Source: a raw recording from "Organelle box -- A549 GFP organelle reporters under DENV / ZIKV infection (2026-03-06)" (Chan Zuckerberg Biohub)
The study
Live human lung adenocarcinoma cells (A549), each well carrying one GFP-tagged organelle marker, were imaged in 3D every 6 hours on a spinning-disk confocal. There were four conditions: two uninfected replicate wells, one with Dengue virus and one with Zika virus. Filming began a few hours after virus was added to the infected wells; no dose is given.

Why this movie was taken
It is one of 18 uninfected control fields for the MAP4 marker (wells A1 and B1); this one is from well B1, so no virus was added. Left panel: GFP-tagged MAP4, a marker for microtubules, as a maximum projection that may not span the cells' whole depth, shown with gamma 0.7 and fixed contrast; the brightest parts can saturate. Right panel: label-free phase of the same field, one plane. There are only 4 frames, at 0, 6, 12 and 18 h after the first; cells can move, divide or detach unseen between them. Scale 0.353 µm per pixel. Bleaching, drift and focus are not corrected. No nuclear or membrane channel is shown. Fields of one well may overlap and are not independent replicates. The field was not chosen for what it shows.

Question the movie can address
Without virus, what happens over 18 h to the number, shape and arrangement of the cells and to the brightness and pattern of the MAP4 signal, if anything?

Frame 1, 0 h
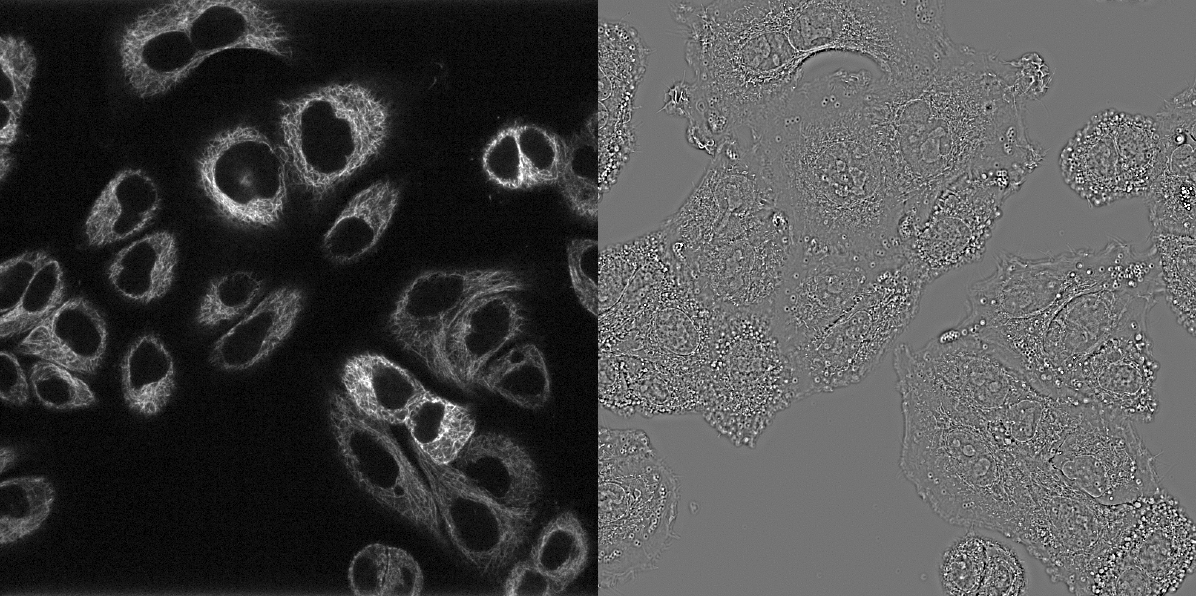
These are A549 lung epithelial cells, whose microtubules carry cargo, position organelles and build the spindle at division. MAP4 binds along the microtubule lattice and stabilizes it, so GFP-MAP4 shows the polymer network. In other mammalian cells, phosphorylation makes MAP4 let go of microtubules (PMC6743305), as happens at mitotic entry. This uninfected well asks how far the network and the population change through growth alone, the baseline for judging virus effects.

At the start, nearly all of the roughly thirty cells look to be in interphase: MAP4 marks dense, curving filaments around dark nuclei that exclude it, and I see no clear spindle. Several nuclei are indented, with the thickest mesh beside the hollow, probably where the centrosome and Golgi sit. A hazy spot over one large nucleus may be microtubules above or below it.

In phase, thin flat margins already join the left and central cells into one sheet, although their MAP4-filled bodies look isolated. Cells cover about 72% of the field and MAP4 only about 29%, so the projection probably misses much of the basal periphery. Bare substrate, about a quarter of the field, leaves room to spread. MAP4 brightness differs between neighbours, which could reflect expression, cell height or microtubule density. Two compact pairs differ: the upper-right one has a bright MAP4 seam and could be binucleate or two daughters, while the lower one is split by a dark, MAP4-free cleft, as expected for two cells pressed together.

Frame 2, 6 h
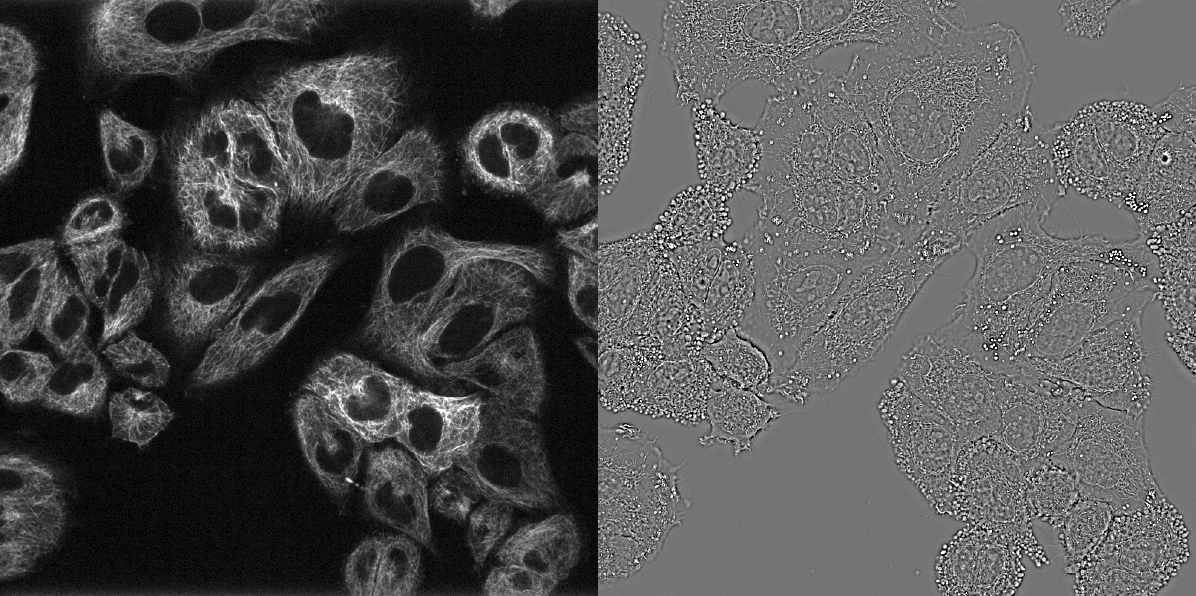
The population is growing by division. Small, paired cells now occupy places held by single larger cells at 0 h, at the edge of the left island and in the lower-right island. There, a short, intense MAP4 spot on the line between two neighbours is probably a midbody, the last bundle of spindle microtubules. No spindle is visible, so any mitosis ran between frames.

The large cell with one round nucleus and a hazy spot now has several dark compartments separated by thick MAP4 bundles, and phase outlines four nuclei there. It probably entered mitosis and left it with cytokinesis failed or incomplete, re-forming several nuclei, though deep lobes of one nucleus could look similar. The lower compact pair keeps its dark, MAP4-free cleft, which favours two cells pressed together; the upper-right pair still shares one outline with a bright seam, so a binucleate cell remains possible there.

MAP4 filaments extend further and resolve individually. Their area grows from about 29% to 49% of the field, while cell cover in phase rises only from about 72% to 76%. Some cells have spread, as the elongated one suggests, but a projection sampling nearer the broad cell base probably explains most of the change.

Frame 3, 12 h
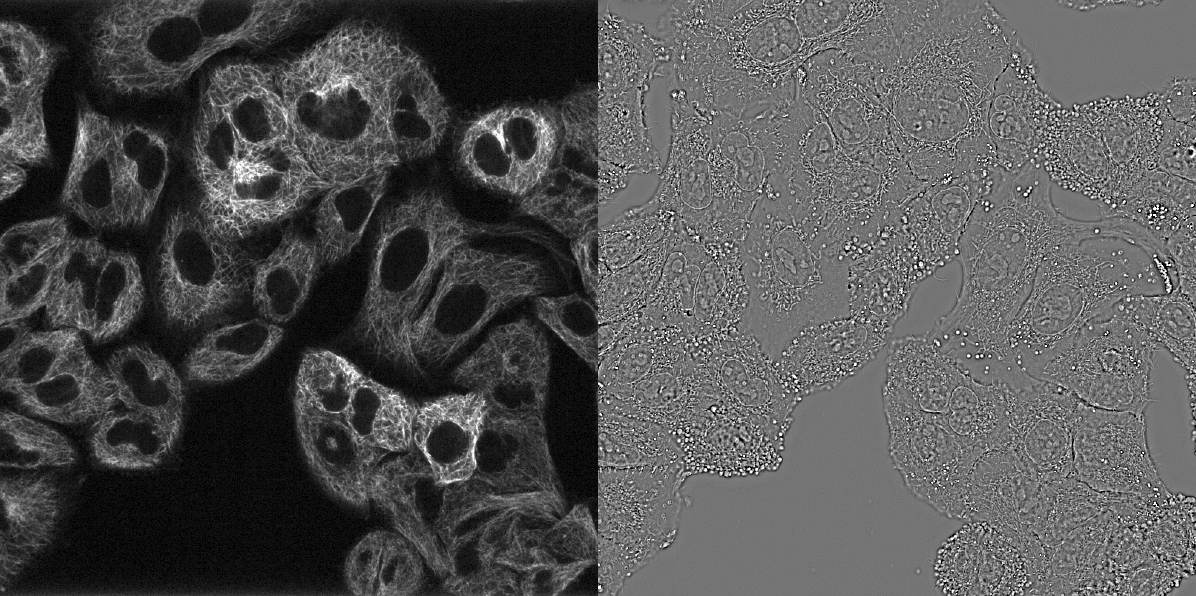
The population keeps growing, and cells born earlier are enlarging. The elongated cell beside the central island has been replaced by two shorter MAP4-positive cells, each with its own nucleus, so it probably divided unseen. A second single cell, at the island's right side, has apparently done the same: two smaller cells now flank its former place. In the lower-right island three MAP4-bright cells stand where two stood, consistent with a bright cell passing its level to both daughters. The small pair at the left island's edge, one with a radial microtubule aster at 6 h, seems to have become two broader cells with full-sized, indented nuclei and dense interphase networks. That is the expected recovery after mitosis: the nuclei expand and the cells respread.

The large multi-compartment cell persists, with MAP4 now densest between its dark compartments, and phase still shows about four nuclei. Lasting 6 h favours multinucleation, while microtubules may be clustering around centrosomes there. The lower compact pair keeps its dark cleft, so it is probably two adjoining cells; the upper-right pair stays ambiguous.

The midbody-like spot is gone, consistent with abscission, though cell movement could hide it. In phase, cell cover reaches about 82%: the central and lower-right islands now touch at both ends of the bare channel between them, isolating an oval gap of roughly 190 µm². MAP4 shows no clear population-wide change in brightness and remains filamentous, so the network is maintained through this growth.

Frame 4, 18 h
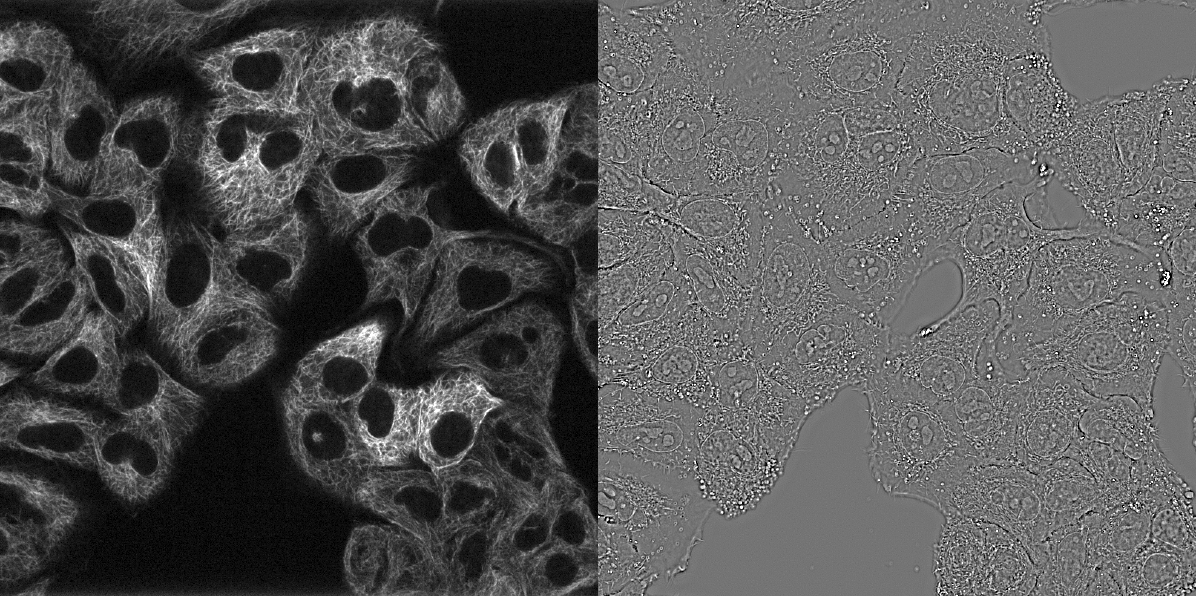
The cells are filling the remaining space as they spread and multiply: phase cover reaches about 86%, mostly by closing clefts at the upper left and advancing into the large bare area below. The oval gap between the central and lower-right islands persists, no smaller than at 12 h. The MAP4-filled bodies of the left cells now abut the central ones, whose thin margins already met. At that contact, a stretched cell has drawn its MAP4 filaments into a dense, parallel bundle along its border, probably aligned by its elongation. The lower-right island holds more small, closely packed nuclei, consistent with unseen divisions, though cells may also have moved in.

The multi-compartment cell's place now holds a mononucleate-looking cell beside one with two clear nuclei and, in phase, a third outline pressed against them. That still makes about four nuclei, so lobes of a single nucleus are less likely; one nucleus may have been set apart by late or partial cytokinesis, or overlapping cells may have separated. The upper-right compact pair has flattened, and a notch from its margin now runs into the seam, which favours two adjoining cells over one binucleate cell.

No clear spindle is visible. MAP4 remains filamentous, without an obvious population-wide brightness shift. Over 18 h, uninfected growth changes crowding and cell shape far more than network integrity.

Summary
A549 cells use microtubules to organize their interiors during interphase and to build the spindle at division. GFP-MAP4 binds the lattice and reports the polymer network. At 0 h, roughly thirty cells, nearly all apparently in interphase, had filaments wrapped around MAP4-free nuclei; in phase, thin margins already joined the left and central cells. By 6 h, small paired cells had replaced some larger ones, and a short, intense spot between two neighbours was probably a midbody, the clearest trace of division. By 12 h, one such pair had apparently enlarged and rebuilt dense networks, two more cells had probably divided, and the central and lower-right islands had met around a small oval gap. By 18 h, that gap remained within a near-continuous sheet, and one stretched cell had a parallel microtubule bundle along its border. Mitosis averages about 45 min across seven human and mouse cell lines (PMC5077699), so its absence from these four frames is unsurprising; spindles do show clearly in some frames of other uninfected fields. Filaments occupied far more area after 0 h, partly through cell spreading and probably mostly because the projection sampled nearer the base.

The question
The movie answers partly. Without virus, nuclei in view rise from about 35 to about 50 by eye, though migration across the field edges contributes an unknown share, and some cells hold several nuclei. Cell cover in phase rises from about 72% to 86% as cells spread and islands join. MAP4 stays filamentous and cytoplasmic in every frame, with no collapse and no obvious population-wide brightness trend: its median grey level where present stays at 64 to 68. The field therefore supports network maintenance during growth. It cannot settle small brightness changes, because focus and bleaching are uncorrected, nor division rates, because mitoses fall between frames. MAP4 area per cell area jumps from about 0.4 to 0.64 between 0 and 6 h, then levels near 0.68. Two other uninfected fields and one field each with Dengue and Zika virus rise over the same interval, while a third uninfected field loses MAP4 area, probably as its imaged planes shift upward in the cells. Such changes in infected wells need not be viral. This is one field from one well.

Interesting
1. Two adjacent cells in the lower-right island are MAP4-bright at 0 h, about twice their dimmer neighbours, and three bright cells occupy that place from 12 h on. This could mean stable reporter expression inherited by daughters, or simply greater cell thickness. I am moderately sure of the persistence and unsure of the cause. Lineage tracking with a constitutive volume marker would separate these.

2. Some nuclei are lobed or carry internal MAP4 spots. One lower-right nucleus has a spot at 12 and 18 h, and probably already at 6 h. Microtubules may run through nuclear folds or lie above the nucleus; I cannot tell which. One large cell appears to pass from one nucleus to about four between 0 and 6 h, and about four remain in its place through 18 h, which raises the separate possibility of failed or partial cytokinesis. The compact pairs look more like adjoining cells: one has a dark cleft throughout and the other a notch by 18 h. Lamin and membrane labels, full z-stacks and five-minute imaging would test this.

3. Compact cells have granule-rich margins in phase from 0 to 12 h, and spread areas look smoother, most widely at 18 h. Flattening may disperse vesicles or lipid droplets, or bring them out of focus. I have low confidence; lipid-droplet and lysosome dyes in z-stacks would test it.

